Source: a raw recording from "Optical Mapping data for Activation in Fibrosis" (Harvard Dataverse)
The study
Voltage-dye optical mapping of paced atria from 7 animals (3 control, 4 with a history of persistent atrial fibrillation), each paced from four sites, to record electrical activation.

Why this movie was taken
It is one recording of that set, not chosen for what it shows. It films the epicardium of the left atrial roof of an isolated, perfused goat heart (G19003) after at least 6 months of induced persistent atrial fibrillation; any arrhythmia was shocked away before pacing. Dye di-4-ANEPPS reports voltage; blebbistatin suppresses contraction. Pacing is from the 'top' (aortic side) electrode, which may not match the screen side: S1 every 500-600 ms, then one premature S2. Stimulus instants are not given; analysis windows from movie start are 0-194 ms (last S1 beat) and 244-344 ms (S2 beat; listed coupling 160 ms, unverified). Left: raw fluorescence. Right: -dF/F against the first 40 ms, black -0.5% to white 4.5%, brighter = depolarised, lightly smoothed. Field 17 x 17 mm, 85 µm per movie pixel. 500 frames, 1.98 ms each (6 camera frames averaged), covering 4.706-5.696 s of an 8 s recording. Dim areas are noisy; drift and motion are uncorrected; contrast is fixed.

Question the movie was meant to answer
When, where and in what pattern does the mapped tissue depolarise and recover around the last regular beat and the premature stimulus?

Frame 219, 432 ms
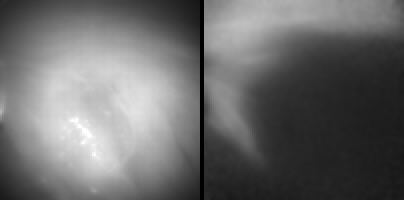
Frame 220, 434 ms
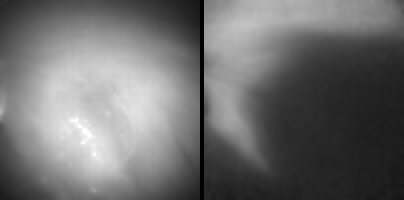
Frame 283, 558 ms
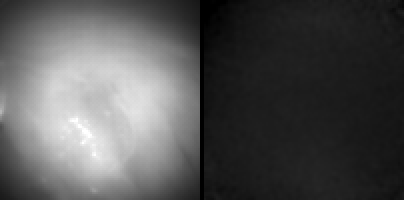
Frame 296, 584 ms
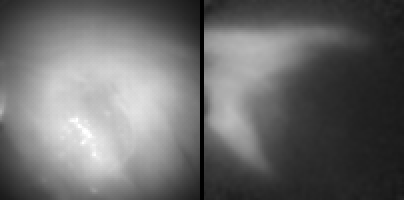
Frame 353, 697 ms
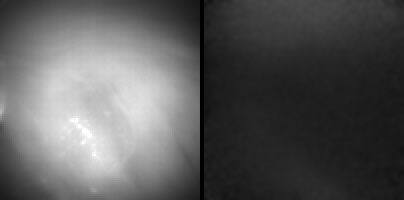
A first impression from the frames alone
The premature beat is followed by four more waves 162-168 ms apart, and the field accounts for only a minor part of each cycle. Seen: after S2, further waves first rise near 405, 568, 730 and 896 ms. Activation inside the field lasts about 30-60 ms per beat, followed by about 100 ms or more with no visible front. S2 reaches the far field edge by about 299 ms and nothing enters until about 405 ms. The interval nearly equals the S1-S2 coupling of about 162 ms where S2 enters. Inference: the driver lies outside or beneath the field. A re-entrant circuit would need a long unseen return path or deeper muscle, whereas a focus needs none. The match to the coupling interval could mean a refractory-limited cycle, coincidence or continued stimulation. A control atrium in the set also beats after S2, so this is not specific to fibrillation history.

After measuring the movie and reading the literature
Extra beat starts fast rhythm that changes entry
In one goat heart recording, an early paced beat was followed by four more electrical waves about 150-165 ms apart; the first came from the same side as the paced beats and the next three from another side, and where they started was not seen.

What cannot be tested comes first. There is no stimulus log, only one surface is filmed and only four waves follow S2. The cause of the rhythm is therefore inferred.

What is seen is clear. After S2, four full waves cross the atrial roof, first detected at 404, 564, 727 and 891 ms. They are neither repeated frames, drift nor saturation, and the raw fluorescence gives the same timing. Averaging to 1.98 ms and light smoothing could not create lags of 13-20 ms. The excerpt does hide how the rhythm ends.

The first reader was right that the field is active for a small part of each cycle: upstrokes cross it in 26-35 ms after S2, and 120-138 ms separate the last from the next first. Counting any rise, activity fills about 28% of frames. My first search for hidden conduction was too coarse, as injected small waves escaped it. A finer search found no rising pixels in four gaps, and detects 2 mm patches of 20 grey levels; smaller or weaker waves, the dim right third and deep layers remain open.

Two statements need correction. The 162-168 ms interval compares different places. Field-entry intervals are 160-166 ms after S2, but local cycles range from 147 to 178 ms. And entry changes: S1, S2 and the first extra wave arrive at the top, with the left flank 13-20 ms later; the next three arrive at the left flank, with the top 15-18 ms later. Every threshold tried agrees.

Re-entry induced by a near-refractory S2 is the best guess, at about 60%. S2 conducts slowly at the top edge, and the protocol gave one S2, shortened to the limit of capture, which could lead to AF. A focus remains possible, with a different first beat or a changed exit. Continued pacing is unlikely, because the last three waves reach the top last.

Of five other movies, two repeat after S2 (control G19008 and AF heart G19004), one gives a single late wave and two give none. Repetition is not specific to AF history. G19004 and G19013 had similar coupling but differ, so coupling alone does not decide. A clear entry switch appears in one of three repeating hearts: this one.

The nearest paper opened is the source, PMC8496790. It mentions S2-induced AF and one top-first early beat assumed to be AF onset. What is left is the detail of entry and timing in one recording: a modest new case of a known event.

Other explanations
(a) Focus or triggered source outside the field, about 25%. FOR: three similar left-entering maps. AGAINST: one fixed focus does not by itself give one top entry then three left entries; a separate first beat or changed exit would. Not excluded.
(b) Breakthrough from deeper muscle at the left flank, compatible with either source. FOR: wave 2 after S2 first appears as a patch (rows 17-51, columns 0-34). AGAINST: the patch touches the screen edge. Not testable from one surface.
(c) Continued stimulation, about 5%. AGAINST: single S2 in the protocol; the last three waves reach the top edge last. No log; electrode side is not certain on screen.
(d) Slow or small hidden propagation within the field, about 10%. AGAINST: a check finds none. FOR: weak small waves, the dim right third and deep layers are below the test's reach.
(e) Frame repeat, drift, saturation or display artefact, under 1%. AGAINST: no repeated frames, drift at most 0.16 camera pixel, right-panel maximum 243, raw panel gives the same lags.

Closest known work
Nearest opened: PMC8496790, the source. Same preparation and protocol; says S2 could induce AF and one AF heart had a top-first beat read as AF onset. Left as new: only the wave-by-wave intervals and the top-to-left entry change in this record.
PMC6072874 (opened, passages): goat AF waves classed as peripheral or breakthrough, few long recurrent patterns. Differs: established AF, electrode array, no S2 onset.
PMC6737394 (opened, passages): minimum-S2 pacing gave unidirectional block and re-entry in atrial models with heterogeneous acetylcholine. Differs: simulation.
PMC7873360 (opened, passages): drug effects on refractoriness and AF cycle length in goats; no coupling test.
PMC9572396 (not opened, search abstract only): 'incomplete re-entry' in AF mapping.
Angel 2015, PMC4729779: tried, not in the open collection. By title and the source's summary probably close; it could already report such onset, so 'not in print' is not claimed.

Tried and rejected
Fixed entry corner: rejected. Constant local 162-168 ms cycle: rejected. Coarse gap search: found empty gaps but failed its positive control, so replaced by a more local search with injected patches. Frame repetition, drift and saturation: rejected. Automatic event counts in G19008 and G19004 were unreliable, re-measured at chosen strong sites. Entry comparison stopped with a script error on the fifth G19004 wave and did not reach G19013; G19004 waves 1-4 and that wave's first site (row 4) were printed. Specificity to AF history: rejected, control G19008 repeats. Literature searches: no report of this onset found.

